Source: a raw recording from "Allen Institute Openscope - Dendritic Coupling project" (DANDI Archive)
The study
The authors image distal apical dendrites and cell bodies of pyramidal neurons together in visual cortex of awake mice, to ask whether dendrite-soma coupling depends on how well visual input matches predictions. Mice were habituated to Gabor sequences and natural movies, whose patterns were violated in later sessions.

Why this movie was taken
It is one of many recordings, from a session with movies only in their habitual forward direction, and was not chosen for what it shows. Head-fixed female mouse 698808 (Rbp4-Cre;Camk2a-tTA;Ai93, 111 days old), free to run on a wheel; lateromedial visual area. Layer 5 pyramidal neurons express GCaMP6f (brighter when calcium rises with activity). Two-photon, two simultaneous planes: left, nominal 20 µm, aimed at apical dendrites; right, nominal 336 µm, aimed at cell bodies. Contrast is fixed but set separately; bright cells may ghost in the other panel. Motion-corrected and denoised; 9.5 Hz, 3 raw frames averaged, so about 0.31 s per frame, 0 to 50.11 s. Scale not recorded. Movies: 'Touch of Evil' 0.7-9.7 and 20.7-29.8 s, 'worms' 10.7-19.7 and 30.8-39.8 s, 'flower' 40.8-49.8 s, with 1 s blank screen between. Mean running speed per 2.5 s bin was 0-4 cm/s.

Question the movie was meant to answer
How does activity in each plane vary over time, and does it relate to the movies, blanks, running or the other plane?

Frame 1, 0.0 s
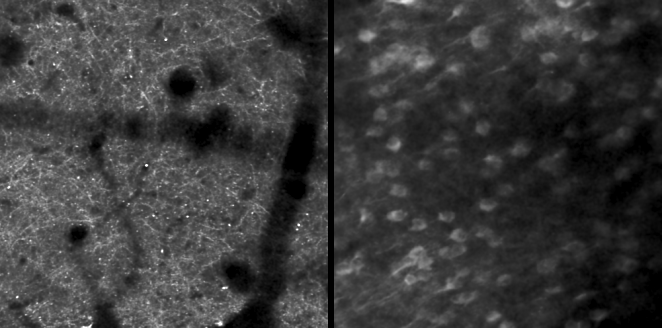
Layer 5 pyramidal neurons span the cortical depth, and this recording samples both ends of them. In the superficial plane, their apical tufts form a dense mesh of fine processes and bright puncta, probably spines or dendrites cut in cross-section, interrupted by unlabelled blood vessels. In the deep plane lie cell bodies, many of them rings with dim centres because GCaMP6f is largely excluded from the nucleus, and some extend oblique processes that are probably apical trunks.

From other work, somata integrate mostly feedforward and local input, while tufts receive feedback and other long-range input in layer 1. Backpropagating spikes and dendritic calcium spikes can link the two compartments. The recording asks whether their calcium signals change together as familiar movies, blanks and slow running alternate. Individual tuft branches cannot be matched to somata by eye.

The first movie starts at 0.7 s, so the animal is probably viewing a blank screen. Most somata are moderate and similar in brightness, with a few brighter cells and a brighter cluster with a thick process. One frame cannot separate activity from high indicator expression or resting calcium. The deep plane darkens toward the side where a large vessel crosses the superficial plane, so vessel shadowing may contribute there, and dimness need not mean silence.

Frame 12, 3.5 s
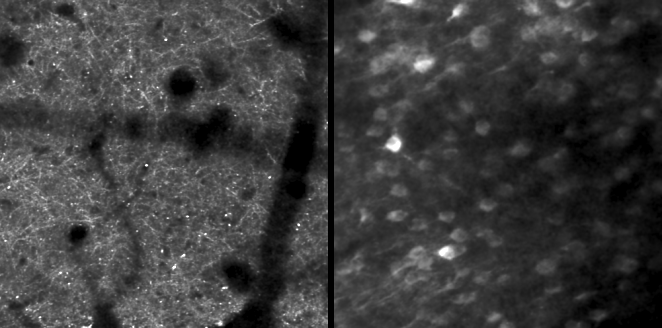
Once the first movie is on, a few layer 5 neurons fire in brief, separate episodes while most stay near baseline. One soma, at the end of the thick process in the bright cluster, flares by 1.3 s and has lost about two thirds of its signal by 2.2 s. Several dimmer cells in the middle and lower field flicker at 1.6 s. A cell at the upper field edge lights up from 2.5 s, and by 3.5 s at least four scattered somata are bright together. Jumps this fast probably reflect spike bursts, with the decay set by calcium clearance and GCaMP6f kinetics. One of these somata also reveals a thin, beaded neurite.

In the tuft plane, short branches brighten near the large vessel and elsewhere at 1.9-2.2 s. Many more segments light at 2.5-2.8 s, starting in the same frame as the edge cell, and most fade by 3.5 s, just as the somatic plane peaks. The two planes therefore rise together but do not peak together, and the active branches and somata may belong to different neurons. The tuft segment near the edge cell's position lights a frame later and slopes the other way, so it is not that cell's ghost. Sparse visual tuning would fit, but one presentation cannot separate it from spontaneous activity.

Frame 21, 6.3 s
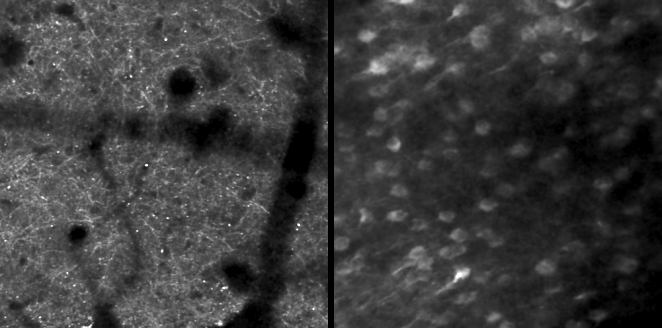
Layer 5 activity passes from one small group of neurons to another while the first movie continues. The soma with the beaded neurite peaks at 3.8 s, when its neurite is clearest, and then takes until about 6 s to approach baseline. A lower soma that was bright at 3.5 s has mostly faded by 3.8 s. The longer signal probably reflects a stronger or more prolonged burst, since calcium summates and must be buffered and pumped out.

Other somata then take brief turns: one by 4.4 s, another more weakly by 5.0 s, and an edge cell at 5.4 s. A cell with a thick process brightens at 5.4 s, dips, and flares with that process by 6.3 s, consistent with calcium entry there during backpropagating spikes. A cell in the upper cluster also rises at 6.3 s, while the lower-cluster cell active at 1.3 s stays at baseline.

In the tuft plane, a row of puncta bright at 3.5-3.8 s fades by 4.4 s. The round spot at 3.8 s has the shape and place of the brightest soma and is its ghost. The mesh then stays largely steady. Somatic bursts are thus not accompanied by field-wide tuft activation. Turnover could follow changing movie content or spontaneous firing.

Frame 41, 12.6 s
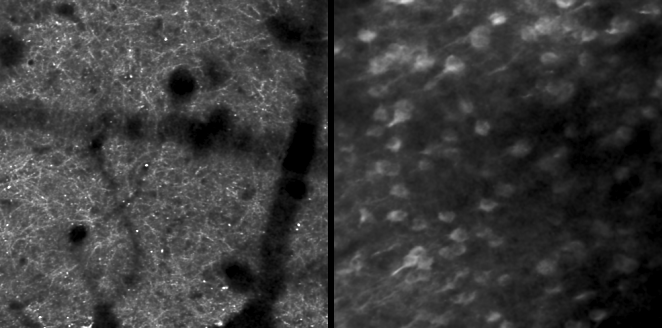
Layer 5 somata fall nearly silent in the last second of the first movie, then a few restart around its offset and go on firing through the blank and the start of 'worms'. The thick-process cell that flared at 6.3 s is near baseline by 7.2 s, when a soma with a process at the upper field edge is bright; that signal fades over about 2 s. Hardly any cell is active from 8.8 to 9.5 s.

At 9.8 s, within about 0.3 s of the movie's end, a winding tuft branch near the lower edge lights along its length for about 0.6 s, together with a mid-field soma. Two other somata follow by 10.1 s, and at 10.4 s a neuron in the lower cluster lights up strongly along soma and thick process, then largely decays by 11.7 s. These cells could be responding to the movie's offset, to its last scenes, or firing spontaneously. The two somata dim and are bright again at 12.6 s alongside others, so at least some cells are active in both blank and movie.

Apart from that branch the tuft mesh stays steady, so the strong lower-cluster burst has no obvious superficial counterpart. Its own tuft may lie outside this field or go unresolved within the mesh.

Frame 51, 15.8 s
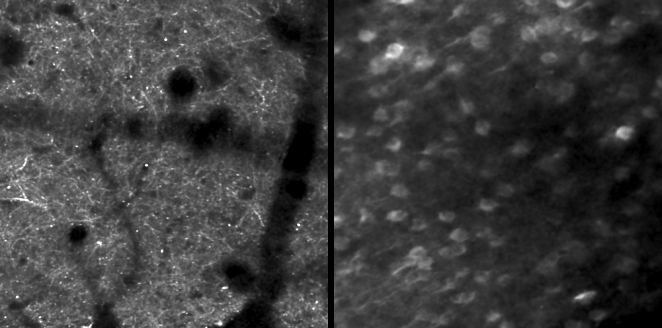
Layer 5 tufts again show clear, branch-level activation, in two brief episodes within 'worms', away from any transition. At 12.9-13.2 s, several scattered branches light together, beside a vessel and across the lower mesh, and mostly fade by 13.6 s. At 15.8 s a forked branch at the field edge and a few shorter segments brighten. Whole stretches of dendrite lighting up fit regenerative dendritic events or invading backpropagating spikes, but the separate branches could belong to one tuft or several.

Somata and deep dendrites are active at the same times. At 12.9 s several upper-field somata and a branching process at the field edge light in the same frame as the tufts, and the group has decayed by 14.2 s. Other cells flare at 14.8 s with only a small tuft change, and three different somata are bright at 15.8 s. The planes thus rise together in both episodes, which is suggestive but does not show that they share neurons. One of the 15.8 s somata lies in the dark zone, confirming that dim regions are not silent.

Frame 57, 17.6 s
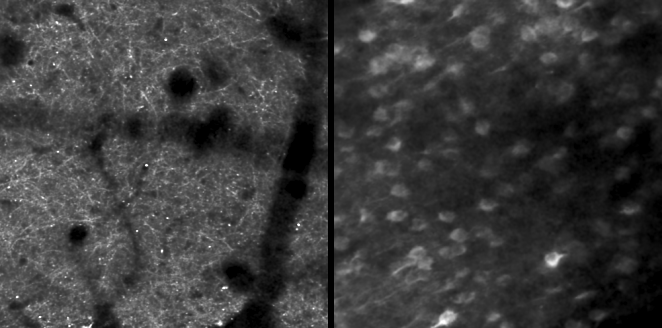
Layer 5 activity subsides in both planes and then restarts only in the somata, all within 'worms'. The forked tuft branch fades by 16.4 s, while other short segments peak at 16.1 s; one last short branch is gone by 16.7 s. Somata overlap with this episode: a left-edge cell joins at 16.1 s and an upper-edge cell flares through 16.7 s. The dark-zone soma peaks at 16.1 s and decays over about a second, whereas the upper-cluster cell that was bright at 15.8 s is near baseline by 16.4 s, probably after a weaker burst.

By 17.0 s the deep plane holds only weak, decaying signals. Two lower neurons then begin rising at 17.3 s and are bright at 17.6 s, each with a proximal process, consistent with fresh spike bursts and calcium entry into the dendrite. The tuft mesh stays steady meanwhile. Their spikes may not invade the tuft effectively, or their tufts may lie outside this field, so this is not evidence of uncoupling within a cell.

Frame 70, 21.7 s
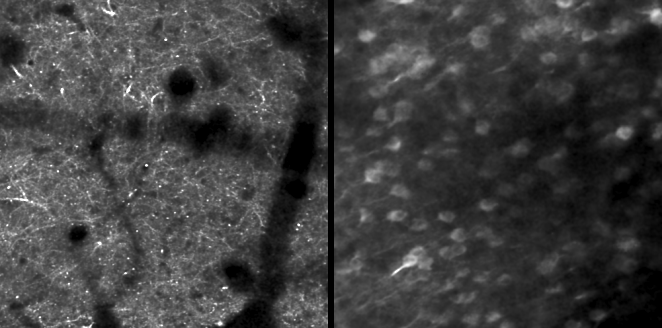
Layer 5 activity dwindles through 'worms', restarts around its end, and then surges in both planes about 1 s into the second 'Touch of Evil'. Of the two lower neurons, the edge cell has faded by 18.3 s, while the other peaks at 18.3 s and then decays over more than a second, probably because a longer burst loaded more calcium. Others take brief turns: an upper-edge cell at 18.3 s and a mid-field cell at 18.9 s.

At 19.9 s, about 0.2 s after 'worms' ends, the winding tuft branch near the lower edge lights again, as it did at 9.8 s after the first movie. The same two somata also return during the blank, by 20.2-20.5 s. The lower-cluster neuron does not. A response of this branch and these cells to movie offset is therefore plausible, although two offsets could be chance. Both planes are quiet again at 21.1 s.

By 21.7 s, scattered tuft branches light together along whole stretches, as does the lower cluster's thick process, more strongly than its soma, with several somata. The forked left-edge branch and the dark-zone soma brighten together, exactly the pair seen at 15.8 s. Repeated pairing fits a shared neuron or shared input. The first presentation also evoked tuft activity 1.2-1.5 s after onset, but in other branches, so the movie did not simply replay one tuft response.

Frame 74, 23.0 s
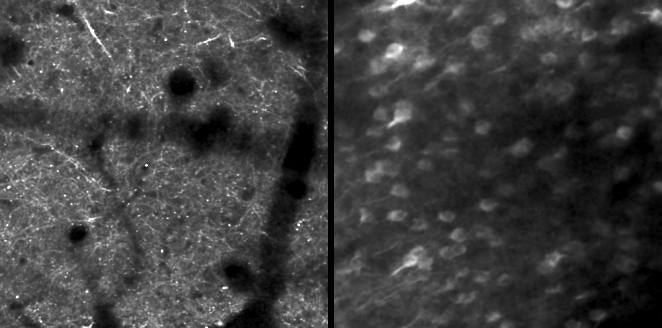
Layer 5 activity turns over quickly in both planes, with a second group of tuft branches and somata becoming active about 2 s into the movie. The lower-cluster neuron, whose process led at 21.7 s, fills its soma at 22.1 s and then decays through 23.0 s. Calcium usually rises faster in a thin dendrite than in a large soma, so this lag does not show that the event began in the dendrite. The dark-zone soma peaks alongside it and fades.

The earlier tuft branches dim, and a different left-edge branch, straight rather than forked, lights briefly at 22.4 s. A long upper branch appears at 22.7 s and lengthens by 23.0 s, joined by segments near the top and beside the large vessel. Meanwhile, somata in the upper cluster and at the upper edge brighten, as does a mid-field cell with its proximal process.

The upper-edge cell also lit about 1.8 s into the first presentation, against about 2 s here, a hint of movie-locked firing. The tufts had an episode at that latency too, but nearly all of its branches differ from those active now. A similar amount of tuft activity therefore recurs, not the same dendrites, which argues more for a shared drive than for branch-specific coding of this scene.

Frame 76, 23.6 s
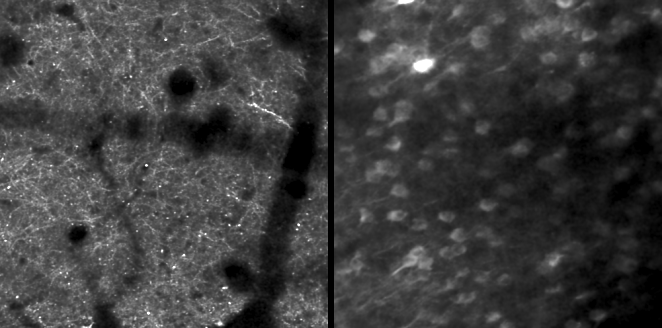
Layer 5 activity narrows to one exceptionally strong somatic burst and one tuft branch as the previous group subsides, about 3 s into the movie. A soma in the upper cluster brightens only slightly by 23.3 s, then saturates the fixed display at 23.6 s. This abrupt jump fits a high-frequency spike burst whose calcium summates. Its neighbour in that cluster and the mid-field cell with a proximal process decay instead, while the upper-edge cell remains bright.

The same upper-cluster soma also fired at 3.5-3.8 s, so it bursts 2.8-3.1 s after the onset of both presentations. This is the clearest sign so far of somatic firing tied to the movie's content, although two repeats can still coincide.

In the tuft plane, the long upper branch and the left-hand one have largely faded by 23.6 s, and the top segments dim slightly later. A beaded branch reaching the large vessel appears at 23.3 s and is strongest at 23.6 s. It does not line up with the flaring soma, so it is not that cell's ghost, and it was dark when the soma fired in the first presentation. That weakens the case that the two belong to one neuron, and dendritic initiation remains unproven.

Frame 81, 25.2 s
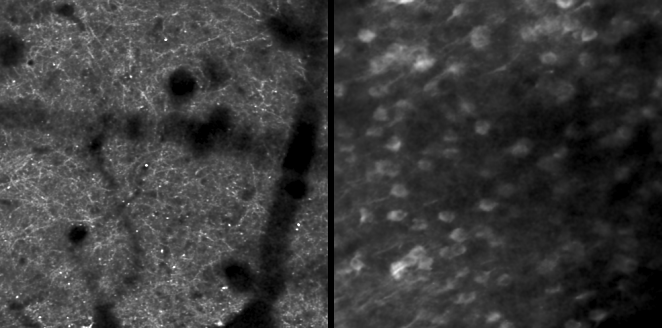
Layer 5 activity now decays much faster in the tuft branch than in the strongly bursting soma, and only the somatic plane clearly restarts. The beaded branch at the large vessel is faint by 24.0 s and back in the mesh by 24.3 s. The upper-cluster soma still saturates the display at 24.0 s, then falls steadily to slightly above its neighbours by 25.2 s. A thin dendrite, with more membrane per volume, clears calcium quickly, whereas a large soma after a strong burst does so slowly. The two decays therefore could differ even within one neuron, and do not settle whether these belong together.

Other somata take brief turns mid-movie: the lower dark-zone cell fades by about 24.3 s, an upper-field cell and a lower-left-edge cell brighten at 24.6 s, and the bright-cluster soma at the end of the thick process flares at 25.2 s. The tuft mesh stays steady throughout, so these somatic events again lack a visible superficial counterpart.

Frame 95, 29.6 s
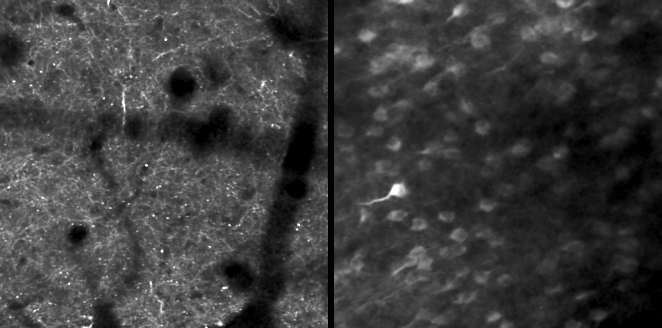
Layer 5 somata keep firing in turn through the second 'Touch of Evil', and near its end a deep dendrite lights with its soma, followed by scattered tuft branches. The bright-cluster cell peaks at 25.5 s and the lower-left-edge cell near 26 s; both fade by 26.8 s, and the edge cell bursts again at 27.7 s. The upper-edge cell with a process stays bright from 26.8 to 29.0 s, probably through repeated firing. A lower soma saturates at 27.4 s and decays by 29.0 s; one thin tuft segment lights briefly at 27.4 s.

A mid-left soma flares at 28.0 s with little change in its process, but from 29.3 s both are intense. Either the second burst drove much more dendritic calcium entry, or the first came from an overlapping neighbour, which its different outline would fit.

At 29.6 s, one frame after that soma, tuft branches brighten beside the vessels and near the lower edge. The lower-edge one is the winding branch that lit at 9.8 and 19.9 s, so it has now been active around the end of three successive movies, of two kinds. This supports a signal tied to movie endings rather than to one scene, though the other branches active now were not seen at the earlier offsets. Shared input or backpropagation remains possible.

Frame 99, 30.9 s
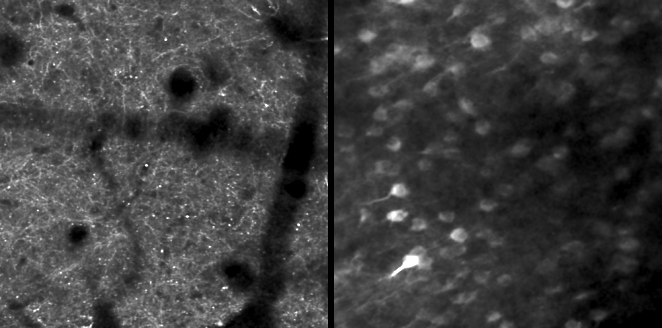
Layer 5 neurons stay active through the blank, so bursting does not require a movie on screen. The mid-left neuron's calcium holds until about 30.3 s and then declines, and by 30.9 s its thin process has lost about two thirds of its signal against 40% in the soma, supporting the view that thin dendrites clear calcium faster. A mid-field cell flashes at 29.9 s, and the mid-left neuron's lower neighbour rises at 30.3 s and peaks at 30.6 s.

The lower-cluster neuron's process brightens at 30.6 s, before 'worms' begins, and its soma and process saturate at 30.9 s. It also fired about 0.7 s after the first 'Touch of Evil' ended, but not after the first 'worms', so a response following that movie's end is now more plausible, although it also fired mid-movie near 22 s and two repeats could be chance.

In the tuft plane, the lower-edge branch is strongest at 29.9 s, just after the movie ends, and the 29.6 s group has mostly faded by 30.3 s. Others light near the upper-left edge, then subside by 30.9 s. The lower-edge branch was active at the first two offsets as well, whereas the upper-left branches were not, so only part of this tuft activity recurs.

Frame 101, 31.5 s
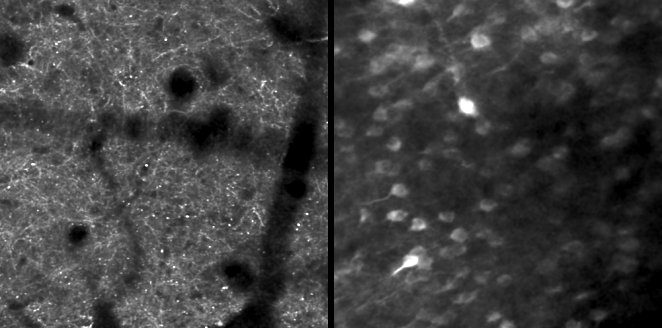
Layer 5 activity moves to new neurons just after the second 'worms' begins, and individual tuft branches respond more briefly than the somata. At 31.2 s a branching tuft segment beside the large vessel lights strongly, with shorter pieces in the upper field, and has lost half its signal by 31.5 s. By then a small V-shaped branch lower down is active, the one that also lit near 2.8, 15.8 and 22 s, and several stretches in the upper-left and central mesh begin to brighten faintly.

A mid-field soma rises at 31.2 s, along with a faint process above it, and saturates by 31.5 s. It does not align with the branching segment, which is therefore not its ghost. That segment peaks before the soma does, but faster calcium kinetics in thin dendrites could explain that without dendritic initiation, and a shared neuron remains unproven. A smaller soma among the lower-left cells also brightens at 31.5 s, while the mid-left neuron and its lower neighbour decay and the lower-cluster neuron stays bright.

The first 'worms' onset had no clear tuft episode, so this does not support movie-locking.

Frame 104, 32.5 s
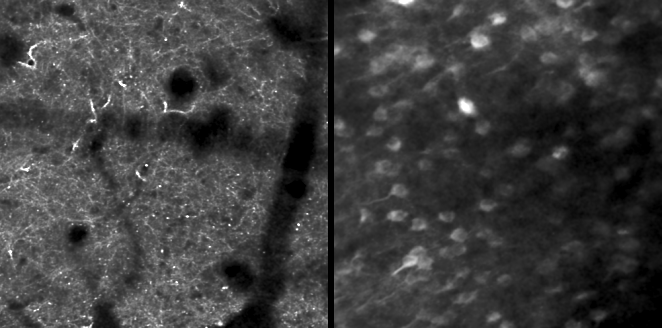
Layer 5 tufts now show one of their clearest branch-level activations so far, and it builds in two steps. At 31.5-31.8 s, stretches across the upper-left and central mesh brighten to roughly half strength. They sag slightly at 32.1 s, and by 32.5 s the same branches flare together, including a bent one beside a vessel and a curved one below the round vessel, joined by a few new ones near the top. A weaker event followed by a stronger one in the same branches fits repeated spike bursts invading a tuft, or synaptic drive that later becomes regenerative.

Somata take turns around it. An upper-field cell saturates at 31.8 s, with a left-edge cell, and both then decay. A dark-zone cell brightens at 32.1 s, and two cells in the upper field join at 32.5 s, coinciding with the tufts without proving shared neurons. The mid-field soma stays intense, while its faint process fades, again fitting faster dendritic clearance. The lower-cluster neuron also declines.

Both planes are at their most active so far while the mouse is on its fastest stretch of walking yet (mean 4 cm/s over 30-32.5 s), so arousal or movement may be raising excitability. One of the two upper-field cells also fired about 2 s into the first 'worms', but the tuft branches differ from those active then.

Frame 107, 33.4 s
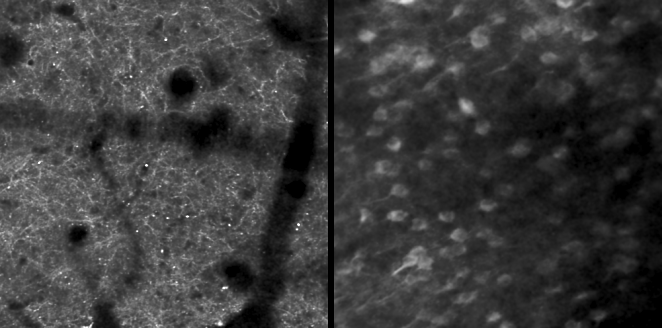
Layer 5 activity subsides in both planes, with no new somatic burst to follow the tuft episode. The tuft branches that lit together at 32.5 s are already much dimmer at 32.8 s and have largely rejoined the mesh by 33.1 s, so calcium entry was probably brief and clearance from these thin processes fast. The mid-field soma loses its saturation more gradually and remains brighter than its neighbours at 33.4 s. The upper-field cells and the dark-zone cell also decay, and the lower-cluster neuron dims slowly.

Strong tuft activation therefore did not recruit a visible delayed wave of firing in these somata, although the tufts may belong to neurons outside the deep field. A thin branch beside the large vessel may be brightening at 33.4 s, but this is weak. In the first "worms", scattered tuft branches lit about 2.5 s after onset; the quiet mesh at that latency now further weakens the case for movie-locking.

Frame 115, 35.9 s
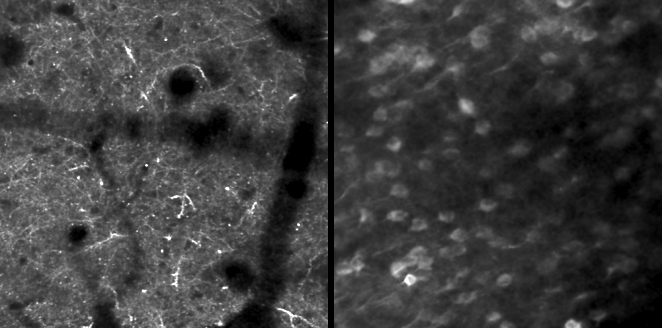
Layer 5 tufts suddenly activate across much of the superficial plane, after two seconds in which only somata had fired. A cell at the tip of the lower-cluster process saturates by 34.4 s without an evident tuft counterpart, stays bright through 35.0 s and is much dimmer by 35.6 s. Its smaller neighbour rises from 34.7 s, and the mid-field soma, almost recovered by 34.7 s, bursts again at 35.3-35.6 s.

By 35.9 s, many branches light along whole stretches, from the round vessel to a forked branch at the lower edge, having been inconspicuous one frame earlier. Such abruptness fits regenerative dendritic calcium entry or backpropagating spikes, in one tuft or several. A lower-edge soma brightens at the same time, but does not align with the forked branch. The wheel is still in this period, so so large a tuft event does not need walking.

This is 5.1 s into 'worms', the same latency as the 15.8 s tuft episode, but the dendrites are different: the left-edge fork and the segments lit then stay dark now, and so do the somata that fired with them. The match in time is therefore probably coincidental and does not support movie-locking.

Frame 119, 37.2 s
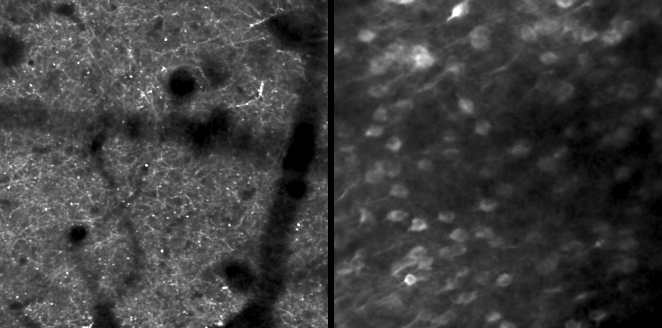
Layer 5 tuft activity passes from one set of branches to another within about a second, and somatic firing then restarts. The widespread event does not end uniformly. The branch beside the lower-left vessel and the curved one at the round vessel strengthen at 36.2 s while a lower-edge branch dims, and most are faint by 36.6 s. Staggered peaks suggest separate branch events or several neurons, rather than one field-wide wave.

At 36.9 s, a different branch lights near the large vessel, with a segment near the upper edge; both persist at 37.2 s. The upper-edge soma rises at 36.9 s and saturates by 37.2 s, the upper-cluster soma brightens, and a lower-left cell joins. The upper-edge segment is one that also lit at 2.5-3.5 s, when this same soma became active, but the soma has fired several times without it. Similar timing fits shared input or backpropagating spikes that only sometimes reach this segment, and a shared neuron remains unproven.

The new tuft episode, 6.1 s into the movie, has no clear counterpart in the first 'worms', and the branches that have just faded are not those active at the matching time then, so movie-locking of the tufts gains no support.

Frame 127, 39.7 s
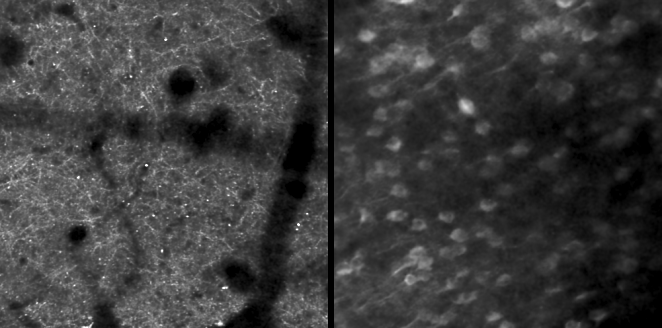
Layer 5 activity narrows to one strong somatic burst and one compact group of tuft branches, which rise together late in "worms". The mid-field soma, probably the one that burst at 31.5 and 35.6 s, is brighter by 38.1 s, with a faint process above it, then saturates at 38.4-38.8 s. In the tuft plane, a long branch and a segment beside the large vessel are just visible at 38.1 s, peak with shorter pieces at 38.4 s, are faint by 38.8 s and gone by 39.4 s. The soma stays above its neighbours at 39.7 s, again fitting slower clearance from a large cell body.

These branches do not align with the soma, so they are not its ghost. The shared onset fits backpropagating spikes or common input, but one coincidence cannot establish a shared neuron.

Meanwhile, the upper-edge soma decays and the upper-cluster soma fades after peaking at 37.5 s; a lower cell flashes at 38.1 s. The first "worms" lacked a clear tuft event at this latency (7.6 s), so movie-locking gains no support.

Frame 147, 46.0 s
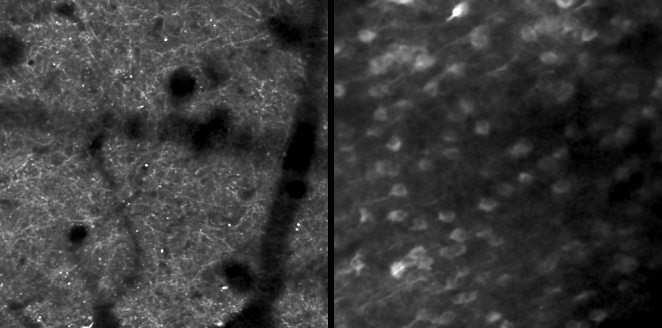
Layer 5 neurons keep bursting in turn through the blank and into 'flower', while the tufts show only small, branch-level signals. The mid-field soma had been decaying at 39.7 s but saturates again at 40.7 s, so it probably burst anew during the blank, alongside a weaker cell with a short process. It is near baseline by 42.9 s. A lower-edge cell flares with its process at 41.9 s, then the upper-edge cell and two upper-cluster somata at 42.5-42.9 s. The lower-left cell follows at 45.1 s, the cell at the tip of the lower-cluster process at 45.7-46.0 s, and the upper-edge cell bursts again by 46.0 s. This cell also fired in the other movies, so it is not selective for 'flower'.

The lower-edge tuft branch that lit around the end of the first three movies stays dark when the second 'worms' ends at 39.8 s, so it is not an obligatory offset response. A left-edge branch lights at 41.9 s and scattered puncta at 42.2-42.9 s. At 42.9 s the short segment near the upper edge, seen before at 2.5 and 37.2 s, lights again just after the upper-edge soma, yet it stays dark when that soma fires at 46.0 s. A long thin branch lights at 43.8-44.1 s, when the deep plane is quiet. 'Flower' plays only once, so movie-locking cannot be tested.

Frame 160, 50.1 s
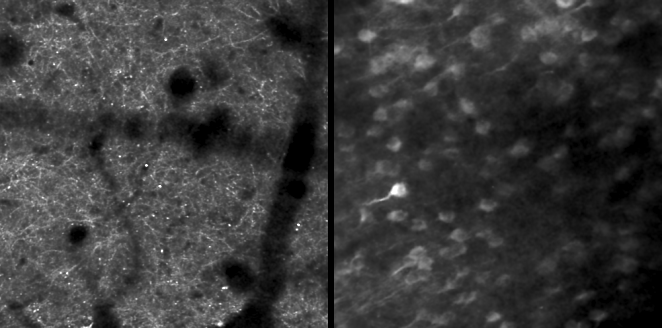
Layer 5 neurons end the recording as they began, with sparse bursts and brief, local tuft events. The upper-edge soma stays bright through 47.9 s and nears baseline by 49.5 s, probably after repeated firing, whereas the cell at the tip of the lower-cluster process has already faded by 46.6 s.

In the tuft plane, a beaded branch near the upper vessel lights along its length at 47.9 s, then separate upper-left segments and puncta at 48.8 s. The beaded branch fades within a frame or two, the others within about a second, and there is no field-wide somatic surge.

The mid-left neuron bursts strongly in soma and process from 49.2 to 49.5 s, while the tuft mesh is mostly quiet. At 49.8 s its process has dimmed more than its soma, fitting faster dendritic clearance, and at 50.1 s both brighten again, so it probably fires a second burst. The first burst precedes the movie's end at 49.8 s, as this cell's burst at 29.3 s preceded an earlier one, so it is not an offset response; the second comes about 0.3 s after the end. The wheel has been almost still for about 10 s, and both planes have been less active than during the walking bouts.

